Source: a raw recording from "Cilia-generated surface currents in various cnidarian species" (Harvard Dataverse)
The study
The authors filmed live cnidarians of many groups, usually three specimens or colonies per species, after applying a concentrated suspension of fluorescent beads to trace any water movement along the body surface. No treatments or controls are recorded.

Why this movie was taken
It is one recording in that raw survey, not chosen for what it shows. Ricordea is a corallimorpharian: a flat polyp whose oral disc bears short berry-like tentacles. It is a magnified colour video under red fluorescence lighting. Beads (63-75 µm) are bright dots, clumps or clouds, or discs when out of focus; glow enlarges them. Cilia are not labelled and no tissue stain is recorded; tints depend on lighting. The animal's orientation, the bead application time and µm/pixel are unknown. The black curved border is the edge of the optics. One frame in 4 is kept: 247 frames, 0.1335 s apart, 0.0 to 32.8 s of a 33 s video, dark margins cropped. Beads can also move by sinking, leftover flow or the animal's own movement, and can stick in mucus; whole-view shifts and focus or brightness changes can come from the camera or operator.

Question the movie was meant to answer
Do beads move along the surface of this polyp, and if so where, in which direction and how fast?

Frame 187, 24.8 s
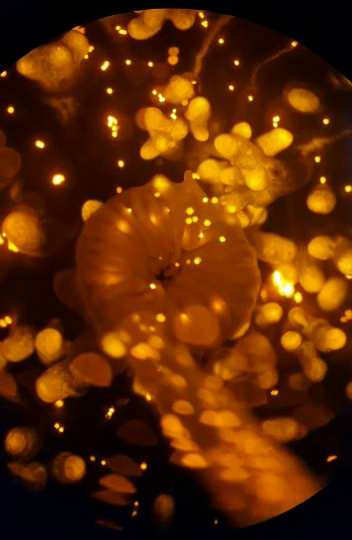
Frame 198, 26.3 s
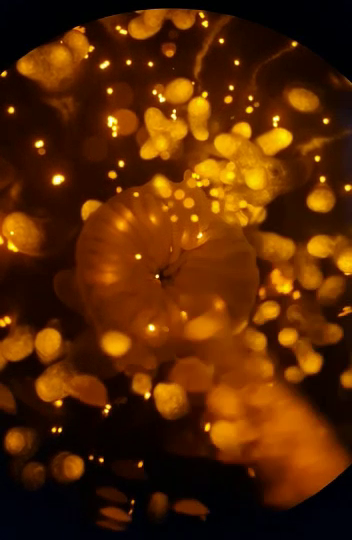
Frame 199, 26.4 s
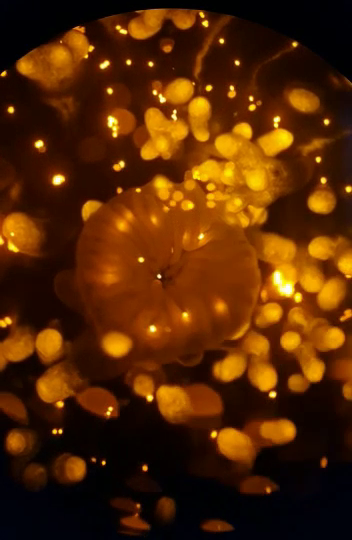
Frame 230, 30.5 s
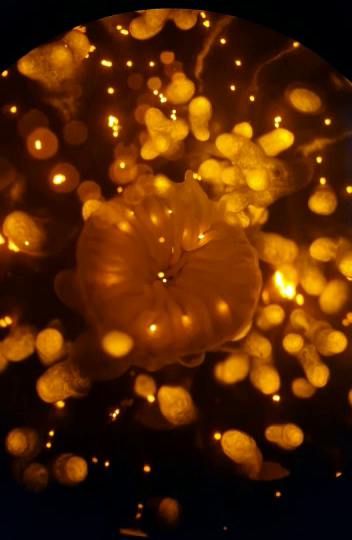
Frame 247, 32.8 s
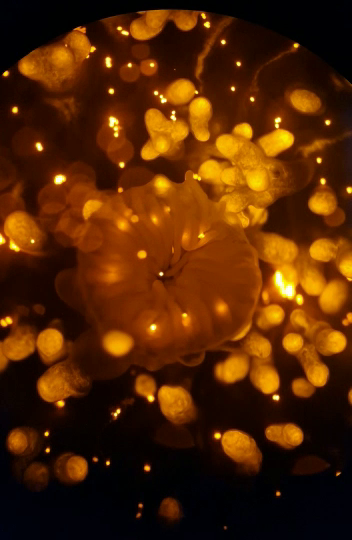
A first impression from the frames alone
A bead circles at the nearly closed mouth, dipping behind a lip fold again and again without being swallowed or expelled. Seen: with the pipette gone, one sharp bead stays at the lip for over six seconds. It slips behind the fold at about 26.0, 27.1, 27.9, 28.8, 30.1 and 32.2 s and re-emerges each time, while the higher beads drift sideways and out of focus. A fading jet should not drive roughly one-second cycles this long. Inference: a small ciliary eddy, perhaps opposed in- and outflow at the pharynx, traps the particle. This may be a holding stage before acceptance or rejection. A rhythmically moving lip could also cover and uncover a nearly still bead.

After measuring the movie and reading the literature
A bead keeps dipping behind a polyp's lip
At the mouth of one mushroom-coral-like polyp, a bead dipped behind the lip six times in about six seconds and came back each time; some of this looks like a tiny local whirl of water, but the driving force was not tested and a moving lip may explain some of the dips.

What was not tested comes first. Cilia were neither seen nor arrested, depth was not filmed, and I did not test the loop direction against position noise. Two of the six dips do not separate a moving bead from a covering lip.

The repeated dipping itself is there. After the pipette leaves, a sharp bead dims or vanishes behind a fold of the mouth at 26.0, 27.1, 27.9, 28.8, 30.0 and 32.3 s, and a bead returns each time, 6 of 6. It starts left of the fold, crosses over, dips four times on the right, 0.80, 0.80 and 1.34 s apart, then returns left and dips again. All three right-hand intervals turn in the same sense, but the first two loops are only about 2 pixels wide and the third uses hand-set positions at an overlap. 'Bobs, perhaps circles' is the fair wording.

For the three dips at 204, 210 and 216 the lip is a poor explanation: between frames 203 and 221 the bead ranged almost 10 pixels, the fold at most 3. A neighbouring bead in the same frames had less than a third of its vertical scatter, and whole-view drift was at most one pixel. Against this, bead and fold correlate at 0.44, the fold fit fails later, and in both left-hand dips the bead fades almost in place, once near an apparent fold shift. There a covering lip remains open.

Of three beads tracked at the lip, one dipped repeatedly. Another came down a groove, turned and rose within about a second and a half. A third overlapped the dipping bead for two frames, after which one of the pair rose away; bead size suggests the original stayed, but a swap is possible. Earlier a bead emerged from the dark mouth. These fit water converging on the lip and leaving upward.

Of three other movies, one has a similar event: a bead bobs for nearly four seconds, then probably drifts off. One, apparently of the same animal, shows a parked bead instead, and one was not informative. Independent animals cannot be counted.

A small local recirculation is the best reading for the right-hand dips, at about 60%; mucus tethering remains possible. Cilia as the motor are inferred, and a holding stage before swallowing or rejection has no support. The file also ends with the bead still there. Small mouth vortices attributed to pharyngeal cilia, and ejected particles, are already reported in black corals. This is a modest possible new case of that kind.

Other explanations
1. Moving lip covers a nearly still bead: about 12% for the whole sequence, but open for the two left dips (196, 243), where the bead barely moves sideways and, at 196, the fold fit also shifts. Against for the dips at 204, 210, 216: bead 9.8 px, fold at most 3 px.
2. Leftover pipette jet or camera shake: about 8%. For: the jet ended only at frame 198. Against: motion continues about 6 s later, neighbours move smoothly, drift at most 1 px.
3. Different beads taking turns: about 10%. For: three beads pass and two overlap at 222-223. It could coexist with local flow.
4. Bead tethered by mucus, bobbing in a current: about 10% as main cause, not excluded; it fits the narrow, nearly linear right-hand path and the bead parked at the lip in specimen_3_imaris. Against: the bead passes from one side of the fold to the other.
5. A regulated holding step before swallowing or rejection: under 5%, untested. 0 beads were seen accepted; the similar bead in specimen_3_rfp drifted away.

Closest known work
Nearest: PMC13319206 (opened), black corals. It reports ciliary vortices, including small ones of 0.25 mm at the open mouth of Stichopathes 'likely driven by pharyngeal cilia', flow to the mouth turning outward, and particles occasionally ejected from the mouth, with ciliary inhibition. Same: a mouth-scale whirl in a hexacoral, with outflow. Left as new: one large bead repeatedly dipping behind a lip fold in one Ricordea movie, plus one similar event, without proof of cilia.
PMC13111671 (opened): source paper; Ricordea currents both to and from the mouth, no lip eddy described in what I read.
PMC7200650 (abstract only): ciliary vortices over Porites tissue, compared with arrested cilia; not a mouth eddy.

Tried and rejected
Moving lip hiding a still bead: rejected as main cause only for the dips at 204, 210 and 216; undecided for 196 and 243, and the fold fit is unreliable from about 222 to 235. Camera drift and duplicate frames and a rhythm shared with neighbours: rejected. Identity swap at 222-223: a stay is favoured by double-Gaussian fits, not proven. Automatic loop search: found the known main-movie case, but its turn score also flagged near-stationary beads, so not used as a count. Orbit in specimen_3_imaris: looked for, not found. Projection and excerpting: there is no averaging, but a flat view can turn bobbing in depth into loops or fading; one frame in four was kept; and the file ends with the bead still at the mouth, so 'not swallowed or expelled' holds only to 32.8 s.

